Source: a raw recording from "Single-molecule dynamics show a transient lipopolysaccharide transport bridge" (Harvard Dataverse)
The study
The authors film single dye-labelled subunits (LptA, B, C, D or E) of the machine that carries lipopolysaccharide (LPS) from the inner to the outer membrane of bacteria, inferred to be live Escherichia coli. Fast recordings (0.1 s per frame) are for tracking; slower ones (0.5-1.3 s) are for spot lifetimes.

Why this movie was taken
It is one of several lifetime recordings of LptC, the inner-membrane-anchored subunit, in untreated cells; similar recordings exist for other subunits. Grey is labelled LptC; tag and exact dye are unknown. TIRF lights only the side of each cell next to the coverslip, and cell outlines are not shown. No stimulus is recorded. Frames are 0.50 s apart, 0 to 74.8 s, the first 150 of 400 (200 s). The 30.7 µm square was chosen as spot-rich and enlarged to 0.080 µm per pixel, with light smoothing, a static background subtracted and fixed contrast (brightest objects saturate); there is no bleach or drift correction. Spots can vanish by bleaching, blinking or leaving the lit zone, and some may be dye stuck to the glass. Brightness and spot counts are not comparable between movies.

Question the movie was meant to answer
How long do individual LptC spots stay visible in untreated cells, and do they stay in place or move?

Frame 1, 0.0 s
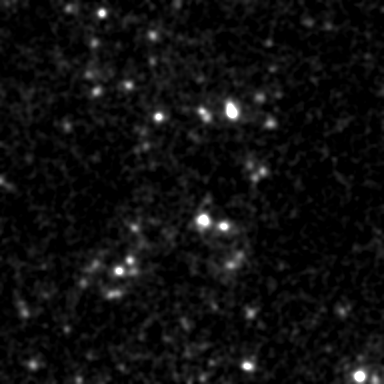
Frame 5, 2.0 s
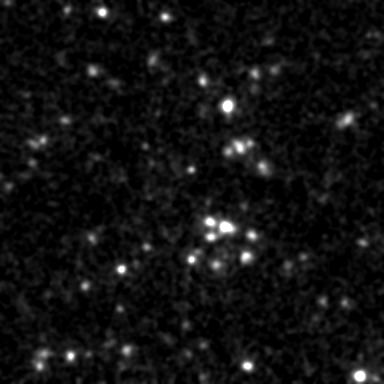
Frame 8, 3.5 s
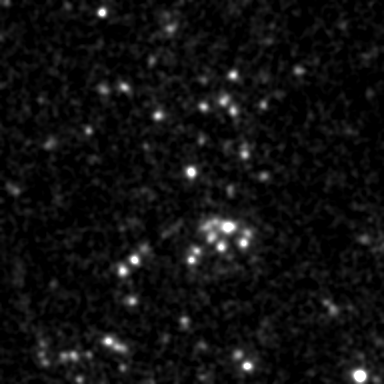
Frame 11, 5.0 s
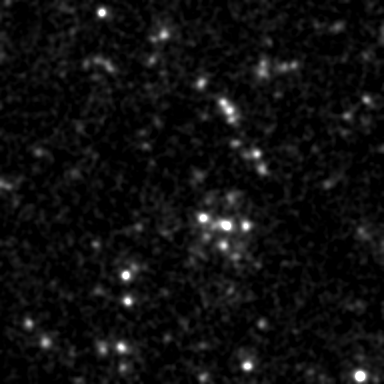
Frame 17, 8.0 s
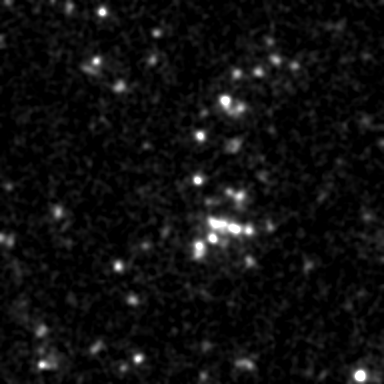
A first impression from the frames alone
Bleaching looks too slow to end most of the 1-6 s LptC holds. Frames: at least two dim fixed spots stay lit for all 74.8 s, an in-cell spot is lit for about 52 s, and visible spots fall only from about 41 to 27 per frame. Simple exponential arithmetic on that fall gives a time constant near 180 s. Inference: if these emitters carry the same dye under similar light, bleaching alone would rarely end a 3-6 s spell, so most endings would be release, motion, blinking or exit from the lit zone. The notes treat bleaching as an equal alternative throughout, so this would sharpen the answer. Caveats: molecules on the unlit side replenish the pool, off-cell spots may be a different or multi-dye object, and dim spots may receive less light.

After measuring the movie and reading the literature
Dye bleaching probably ends few LptC stops
Dye spots stuck off the cells were lost only about one-fifth to two-fifths as fast as LptC spots inside cells over the first 1-7 seconds, so bleaching probably ends a minority of LptC's short pauses; but the first reader's 180-second bleaching time does not hold up, and one of four LptC movies does not show the difference.

What is missing comes first: fixed cells or several frame intervals at equal exposure would decide whether dye loss ends LptC holds, and neither is offered. What follows compares loss rates, not causes.

LptC sits in the inner membrane and pauses when caught in a larger assembly, so its pause length means something only if the dye outlasts it. The first reader argued that it does, from permanently lit spots and a slow fall in spot number, and put bleaching near 180 s.

The description holds: two dim spots and the lower-edge core are lit in at least 146 of 150 frames, and counts fall by about a third. The number does not. The count time constant runs from 134 to 279 s with threshold and 118 to 472 s between movies, while brightness falls 60%. The spots were chosen because they lasted; neighbours go dark in single steps after 8, 20 and 38 s.

Timing all 142 fixed emitters lit >=7 s in four LptC movies gives 18.3 s of further light (14.4-22.9), but that cut hides dyes that die early. Without it, isolated off-cell spots (n=77) are lost at 0.32 per second at 1-2 s, 0.21 at 2-3 s and 0.10-0.11 at 3-7 s; spots in or near cells (n=2613) at 0.81, 0.69 and 0.55-0.35. Off-cell loss is thus 18-39% of in-cell loss at 1-7 s, 47% at 7-15 s, and equal beyond 15 s. Planted spots were timed correctly. If the off-cell spots are the same dye in the same light, bleaching is a minority ending for short holds and a full competitor for long ones.

Evidence against deserves weight. One of four LptC movies shows no clear difference. Brighter off-cell spots last only 2.4-4.4 s (n=24), no better than LptC in cells, so the dim long-lasting ones might be something else; yet bright spots lasting 20-50 s also exist. A cruder first comparison showed little difference in three movies. LptA and LptB have too few isolated spots (3 and 5) to test. In crowded cells about half of main-movie runs of three or more frames survive shuffling frame order, so some in-cell 'endings' are not endings of holds, which flatters the comparison. A test for missing light after holds was insensitive.

The source paper could not be opened; its title and a citation suggest that it reads lifetimes as bridge lifetimes. Separating bleaching from release is routine: PBP2 in E. coli by two intervals, CREB by a dye control. This is a useful, limited check, not a discovery.

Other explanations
1. Bleaching near 180 s (about 10%). For: only one of eight main-movie emitters beyond 25 s ended. Against: pooled loss times 18-41 s. Possible only if most fixed spots detach; spots do arrive on bare glass mid-movie.
2. Bleaching or dark states end most short holds (about 20%). For: brighter off-cell spots last only 2.4-4.4 s (n=24), close to the in-cell 2.4 s; other3 shows no contrast; early off-cell loss is quick. The dim long-lasting majority may not be the same dye. Against: bright single-step spots last 20-50 s in the same movies; in the >=7 s set, brighter classes do not die sooner (22.7 and 26.3 s v 11.5 s). Similar light returns after bright emitters end in 4/35 cases v 2/38 before start, so little 1-6 s blinking is seen in long emitters.
3. Many of the shortest 'holds' are chance successive visits or merging in crowded cells. Partly shown: frame shuffling keeps 263 of 521 main-movie runs >=3 frames and 71 of 242 runs >=4 frames, 1 of 38 runs >=8; in other3 271 of 286 at >=3. This inflates the in-cell loss rate and so flatters the off-cell/in-cell ratio.
4. Permanent emitters are debris or multi-dye objects: likely for the saturated corner, unresolved for (145,145), which never steps.

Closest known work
Nearest opened: PMC7089770, E. coli PBP2 in TIRF, 1 s and 12 s intervals fitted jointly to separate bleaching per frame from unbinding plus leaving the lit zone. Same question, decisive test; differs in protein and in using msfGFP.
PMC4454023 (opened): TMR-labelled CREB, bleaching 13.8 s v residence 4.8 s, so residence is mostly dissociation. Same argument; in vitro with a direct dye control.
PMC7000831 (opened): says bleaching is indistinguishable from dissociation in tracking; corrects with immobile molecules or time-lapse.
PMC12498426 (opened): cites the source's lifetime result; no bleaching measurement in the passages read.
PMC10842706 (source): not openable. PMC9972910, PMC8727689: search hits only.
Left as new: only a rough loss-rate ceiling for these LptC movies, not a method or biological result.

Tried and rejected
Before/after light test: 0.03 of a spot (CI -0.12 to 0.17) for 4-12 frame holds, but long emitters also gave none (-0.10, CI -0.56 to 0.41); no shown sensitivity, not used.
First in-cell/off-cell split: went against the claim (off-cell further time after >=3 frames only 3.7, 3.5, 2.4 and 6.5 s in the LptC movies, v 1.8, 2.6, 3.4 and 1.5 s in cells). Its mask put long isolated emitters inside 'cells' and flickering dim spots were broken up, so it was replaced by a neighbourhood test with a planted-spot control.
Count decay and brightness decay as bleaching clocks: threshold dependence, zero-clipping (39% of pixels zero; in-cell zeros rise 10% to 41%), fading background.
Could processing have made it? The frames are single time points, not projections, and the long and short spots are visible in them. But smoothing, static background subtraction, fixed contrast and clipping can flatten the count curve and dim permanent spots; saturation hides steps in bright spots; the crop is spot-rich, so crowding is above average; only 75 of 200 s is present, so long times rest on censored spots. The off-cell/in-cell comparison shares the same processing, but in-cell background is higher.

